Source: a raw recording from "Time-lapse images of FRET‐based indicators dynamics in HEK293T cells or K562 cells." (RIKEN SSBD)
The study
Clustered protocadherins are cell-surface adhesion proteins involved in neuronal self-recognition. The dataset tests FRET indicators of protocadherin binding between cells, comparing original with optimized linkers and matched with mismatched protocadherin pairs.

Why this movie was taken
It is one of several close-ups of single donor-acceptor contacts, here the matched γB2 pair with original (pre-optimization) linkers. Live HEK293T cells were transfected separately, mixed and imaged 24 h later. One population expresses mouse γB2 with the donor mTurquoise2 in EC1, the other γB2 with the acceptor Venus in EC5; both lack the intracellular domain. Top, cyan: donor (405 nm excitation). Bottom, yellow: acceptor excited directly at 515 nm, not a FRET channel. Both panels show the same 27.6 x 7.2 µm field. One confocal plane, 60 frames about 1.06 s apart, 0 to 62.6 s. Between frames 10 (9.5 s) and 11 (10.7 s) a 515 nm pulse was aimed at an undrawn 2.8 µm circle, about 76% from the left and 44% from the top of each panel. Donor brightening there would indicate FRET. Images are lightly smoothed, enlarged 3x, with fixed contrast and no drift or fading correction; the brightest pixels in both channels saturate.

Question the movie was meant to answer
Does donor signal at the contact change when the acceptor is bleached, and if so, where and when?

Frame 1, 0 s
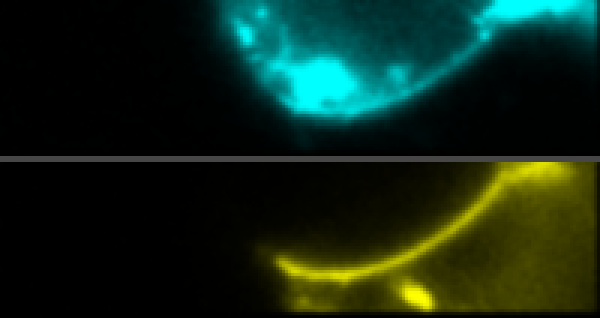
Two HEK293T cells are pressed together, and γB2 protocadherin on each probably holds a shared contact. In structures of related protocadherins, partners from opposing cells bind antiparallel, EC1 against EC4 and EC2 against EC3. That pairing should bring mTurquoise2 on EC1 of one cell near Venus on EC5 of the other, so excited donors pass energy to Venus and shine less. Removing the intracellular domain leaves the binding ectodomain and, in other work, often improves surface delivery.

The donor cell bulges into its neighbour, and both proteins trace the same curved interface. Venus forms a continuous band, much brighter than the acceptor cell's diffuse interior, consistent with γB2 gathering at the contact, though too little of that cell's free membrane is visible to prove it. Donor along the same arc is thinner and dimmer than the donor cell's saturated internal mass and puncta, probably protein in secretory or endocytic compartments. The acceptor cell also holds a bright internal body.

This is the unbleached baseline. The pulse will destroy Venus on the rising arm of the arc; if pairs are within FRET range, donor should brighten there. Overlap alone does not show binding, and the donor's dimness could reflect either quenching or low abundance.

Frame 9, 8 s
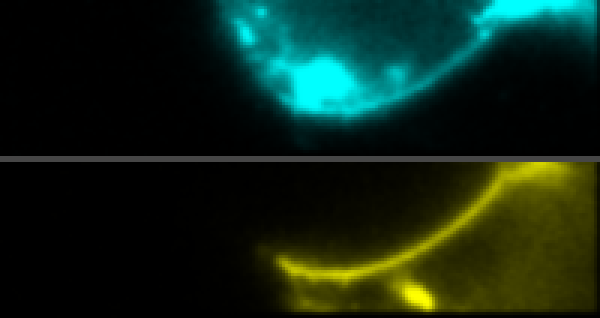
The two cells hold their contact steady before the pulse: over 8 s the γB2 interface keeps its curve, and neither cell advances, retracts or visibly remodels it. The donor line along the arc shows no lasting change. Venus looks at most slightly dimmer, along the contact and in the acceptor cell's interior alike, which fits mild fading from repeated 515 nm imaging better than loss of γB2 from the junction.

A steady band does not mean fixed molecules. γB2 could be diffusing, or binding and releasing, with gains and losses balanced, and unbleached images would not reveal it. The donor cell's small peripheral puncta change slightly in shape, perhaps through vesicle movement in or out of the plane, while its large internal mass and the acceptor cell's bright body stay put.

With the membranes this still, an abrupt donor rise confined to the bleached stretch would be hard to blame on cell movement.

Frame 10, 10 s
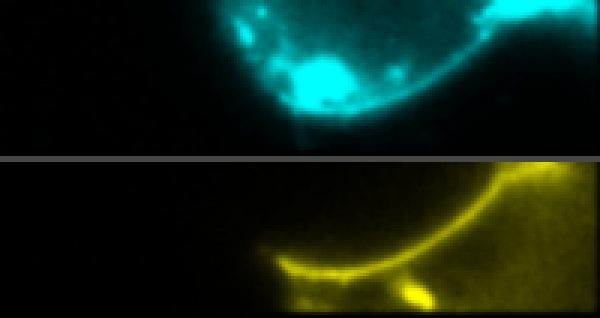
The γB2 contact is still in its resting state. Venus runs unbroken along the whole arc, including the stretch about to be bleached, so this is the last baseline image before the pulse, at about 9.5 s. Neither cell has shifted its membrane, and the donor line along the rising arm shows no convincing change in brightness. Any energy transfer from mTurquoise2 to Venus therefore still appears to be at its starting level.

The only visible difference is inside the donor cell, where a small punctum just behind the contact looks slightly more compact. This is probably a γB2-carrying vesicle jiggling or shifting through the focal plane, though a difference this small could also be noise. It should not be read as protein being delivered to the junction. These puncta do matter for the next frames: one drifting against the membrane could mimic a local donor rise, whereas unquenching should follow the membrane line where Venus is lost.

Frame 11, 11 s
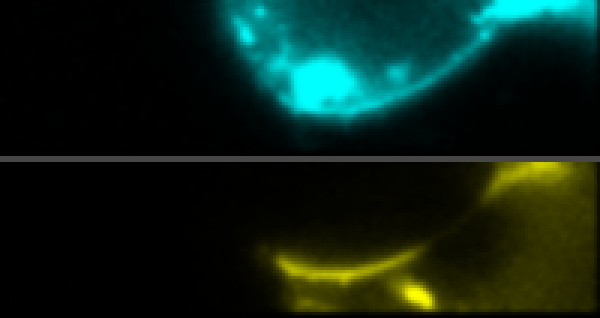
The pulse has destroyed nearly 90% of Venus fluorescence along the rising arm of the contact, leaving a gap about 4 µm long at half depth, longer than the 2.8 µm target, with only a thin residual thread running through it. The γB2 band on either side survives, dimmed by about 10-12% in the same step, so the bleaching light reached beyond the circle. The junction itself has not opened: the donor cell's membrane still runs unbroken through the gap on the same curve, so γB2 is probably still there, with dark acceptors. The acceptor cell's interior beside the gap, already a dim area before the pulse, has also lost most of its Venus.

Along this stretch mTurquoise2 steps up by about 7%, several times its flicker, while the donor on the neighbouring arc does not rise and the nearby punctum has not moved onto the membrane. This is what unquenching predicts: donors that were passing energy to Venus across the contact now emit it themselves. Bleached YFPs can yield a cyan-emitting product, and other cyan proteins can brighten under yellow excitation (PMC3072413). Yet the donor channel gains almost nothing in the acceptor cell's bleached interior, and scarcely changes inside the donor cell just behind the contact, so FRET between matched γB2 pairs fits better. One frame is thin evidence, and a mismatched pair would be the cleaner control.

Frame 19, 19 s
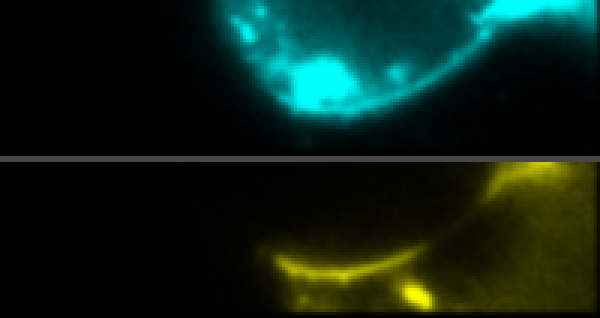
The bleached stretch of contact stays almost empty of fluorescent Venus for the next 8 s, so γB2 from the neighbouring junction is not rapidly replacing the bleached molecules. The edges of the surviving band do not move inward, and the thin thread left by the pulse gains only a percent or two of the original signal. This fits molecules held by binding across the contact and perhaps packed side by side: related γB4 without its intracellular domain builds an ordered zigzag array between HEK293 cells (PMC11830823). However, slow membrane diffusion across a gap this wide could look similar this early.

Inside the acceptor cell, the dark patch beside the contact regains a few percent within a second or two and then levels off. A freely soluble protein should have refilled it within about a second, so most of this pool is probably membrane-anchored γB2, perhaps in the ER, or surface membrane seen out of focus.

The donor line through the gap rises a little further by 12 s, to about 10% above its baseline, and holds there, while the unbleached arc does not rise. Lasting unquenching is expected while acceptors stay dark, but a stable photoproduct would persist too, so persistence alone does not settle it.

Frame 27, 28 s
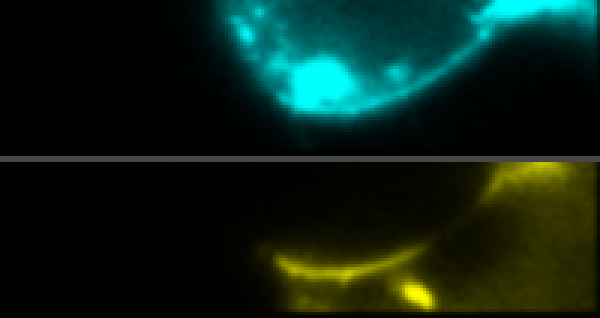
The γB2 junction remains locked in its bleached state. About 18 s after the pulse, the stretch carries only the same faint Venus thread, no brighter than at 19 s, and the surviving bands on either side keep their ends where they were. By a simple one-dimensional estimate, a membrane protein diffusing freely at about 0.1 µm²/s would by now have refilled some 30% of the middle of a 4 µm gap. This strengthens the case that most γB2 here is held in place, probably by binding across the contact and perhaps by lateral packing, although crowding alone could also slow it.

Inside the acceptor cell, the dark patch beside the gap is still visible and no brighter. This again argues against a freely soluble pool and suggests slow exchange within internal membranes.

The donor cell keeps a continuous mTurquoise2 line through the gap, still about 10% above its level before the pulse. With acceptors still dark, steady unquenching is expected, but a lasting photoproduct would look the same.

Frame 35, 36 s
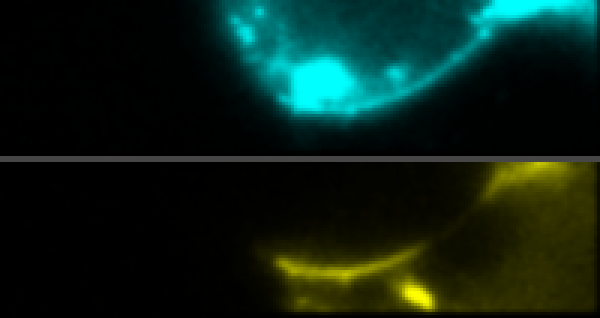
The γB2 contact stays in its bleached state, about 26 s after the pulse. The faint Venus thread across the gap has been there since the pulse and is not strengthening, and the ends of the surviving bands have not closed in. The thread is therefore mostly molecules that escaped bleaching, and acceptor γB2 here exchanges slowly. The surviving bands themselves have lost about a quarter of their starting Venus, partly in the pulse and partly through continued 515 nm imaging.

mTurquoise2 along this stretch stays about 10% above baseline, with no fall beyond frame-to-frame flicker. With so little fluorescent Venus back, re-quenching would be too small to see, so the steady donor line fits lasting unquenching without adding new evidence for FRET.

Outside the gap, the donor membrane beneath the large internal mass carries a small knot, unchanged in this interval. Venus has a bright spot at the same place, so this is probably a membrane fold or local γB2 cluster shared by the two cells. The internal mass changes its outline only slightly.

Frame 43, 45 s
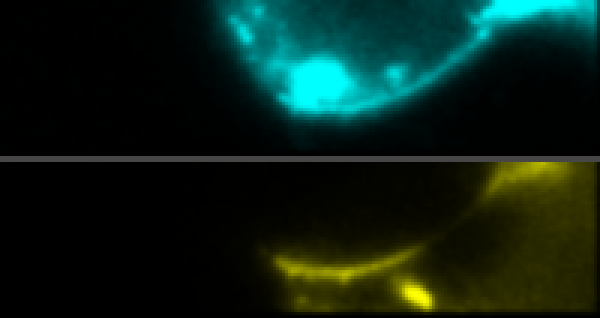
The γB2 junction barely changes between 36 and 45 s, and about 35 s after the pulse the bleached stretch still holds only a faint Venus thread, which is now slowly fading along with the rest of the acceptor signal. The surviving bands end where they did before, so most γB2 along the contact is still not trading places with its neighbours. In the acceptor cell, the dark patch beside the gap persists with soft edges, consistent with slow exchange in its internal pool.

The donor cell's mTurquoise2 line through the gap holds its level, about 10% above baseline, within flicker. This is compatible with donors staying unquenched beside dark acceptors, but does not exclude a stable photoproduct.

The donor cell's visible activity is internal: its large mass has drawn in slightly, and puncta along its far flank change shape, probably membrane compartments shifting through the focal plane. The membrane knot beneath the mass and its Venus counterpart persist.

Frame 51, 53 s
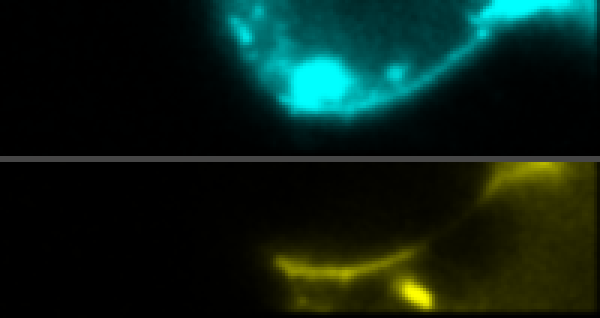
The γB2 junction is still in its bleached state about 43 s after the pulse, with only a faint Venus thread across the gap and the surviving bands ending where they did before. Most acceptor γB2 is therefore still exchanging slowly. Those surviving bands are about a third dimmer than at the start, partly from the pulse and mostly from repeated 515 nm imaging, and such fading hides part of any slow recovery. Measured against the fading bands, though, the gap still shows almost no gain. How much of the immobility comes from binding rather than crowding would need the same bleach on γB2 in non-contact membrane.

The donor cell's mTurquoise2 line through the gap stays about 10% above baseline, so the donors show no re-quenching, as expected while their acceptors stay dark.

The contact has crept about 0.1 µm toward the donor cell since the start, with donor and Venus lines moving together, so the two membranes remain joined and the shift is probably slow drift. Inside the donor cell, the small dim cleft between the large mass and the membrane, present from the first frame, remains; nothing shows the mass delivering γB2 to the contact.

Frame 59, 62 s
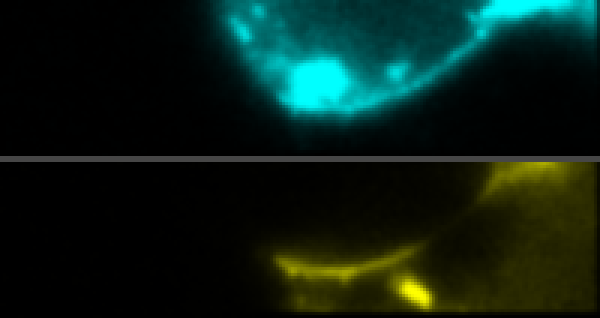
The γB2 junction ends the movie much as the pulse left it. About 52 s on, Venus is still only a faint thread across the bleached stretch, and the surviving bands, now 30-40% dimmer than at the start, have not closed in. Most acceptor γB2 at this contact therefore exchanges slowly over a minute. The dark patch inside the acceptor cell also persists with soft edges, so its internal pool is slow too.

The donor cell's mTurquoise2 line through the gap holds within flicker once the contact's slow drift is followed. This says little about donor mobility: a donor arriving from next door would also meet dark acceptors and stay unquenched.

The movie's answer is a donor gain of about 9-10% along the bleached stretch, present in the first image after the pulse, complete by the second and not reversed, while donor on the unbleached arc slips about 5%. That fits FRET between matched γB2 pairs, perhaps weak with these original linkers or diluted by unpaired donors. Fully excluding direct effects of the pulse on the fluorophores needs the mismatched pair, or donor-only and acceptor-only bleaches.

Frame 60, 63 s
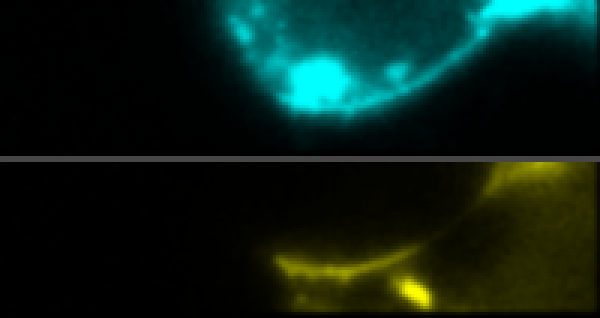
The γB2 junction does not visibly change in this last one-second step, so the movie closes with the contact still in its bleached state, about 53 s after the pulse. Venus remains a faint thread across the gap between the same two surviving bands, and the acceptor cell's dark internal patch persists. The donor cell's mTurquoise2 line stays continuous there, differing only by flicker.

Inside the donor cell, the large mass keeps its cleft, and the punctum behind the contact looks slightly more diffuse without joining the membrane. One frame of such change is probably compartment jitter or noise, not delivery of γB2.

The conclusion stands: the donor gain of nearly a tenth after the pulse fits FRET between matched γB2 pairs, with a photoproduct not wholly excluded, and most bleached acceptor γB2 was not replaced within a minute.

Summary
Two HEK293T cells share a curved junction where γB2 ectodomains probably bind across the gap, bringing mTurquoise2 on the donor cell near Venus on the acceptor cell. From 0 to 9.5 s the junction held steady: Venus formed an unbroken band and mTurquoise2 a thinner line on the same arc. By 10.7 s the pulse had removed nearly 90% of Venus fluorescence from a stretch about 4 µm long at half depth, wider than the 2.8 µm target, and most of it from the acceptor-cell interior beside it. The donor membrane stayed continuous there and brightened by 7%, reaching about 10% by 12 s, as expected if donors had been passing energy to Venus. Until 62.6 s the gap carried only the faint Venus thread left by the pulse; the surviving bands faded to 30-40% below their starting level without closing in. Most acceptor γB2 was therefore not replaced within about 52 s, perhaps because binding holds it in place. The donor gain did not reverse, which fits acceptors staying dark. Apart from a drift of about 0.15 µm and small changes in internal compartments, both cells kept their arrangement.

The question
Yes. mTurquoise2 brightens along the bleached stretch, in the first image after the pulse (10.7 s), by about 9-10% once settled, against flicker of under 2%. With the contact's drift followed, the gain holds to 63 s, while donor on the unbleached arc slips about 5%. Place and timing fit FRET between matched γB2 pairs. A cyan-emitting Venus product is unlikely to explain most of it: the acceptor cell's bleached interior gains so little donor-channel signal that, scaled to the Venus lost, it would account for about a fifth of the rise at most. Brightening of the donor by the pulse itself, reported for other cyan proteins (PMC3072413), is also disfavoured, because the donor-cell interior just behind the contact rose only about 2-4%. Neither is fully excluded without a mismatched pair, or donor-only and acceptor-only bleaches. The gain is small for its kind: by a similar measure, three other matched contacts with original linkers rose about 14-21%, and two with optimized linkers about 26 and 42%. Saturated donor regions cannot report a rise.

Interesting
1. Junctional acceptor γB2 barely recovers in 52 s: relative to the fading bands, the gap rises only from about 13 to 15-16%. It could be held by trans binding, lateral packing or crowding; related γB4 without its intracellular domain forms ordered arrays between HEK293 cells (PMC11830823). I am confident that recovery is slow, but not of the cause. Bleaching non-contact membrane and binding-deficient γB2, followed for several minutes, would separate these.

2. The acceptor cell's internal Venus also refills slowly, leaving a soft-edged dark patch at 63 s. Part of this patch was already dimmer before the pulse, and the loss spreads well beyond the target. This makes a freely soluble pool unlikely; membrane-bound γB2 in ER is plausible, though the pulse may have depleted the pool above and below the plane. An ER marker and a smaller bleach spot would test it.

3. The donor cell holds much of its visible γB2 in a large internal mass and puncta, while the acceptor cell shows one bright body and diffuse signal. The EC1 tag might hinder export, or expression may simply differ. This is speculative from one cell pair. Surface staining and organelle markers across many cells, with the fluorophores swapped, would tell.

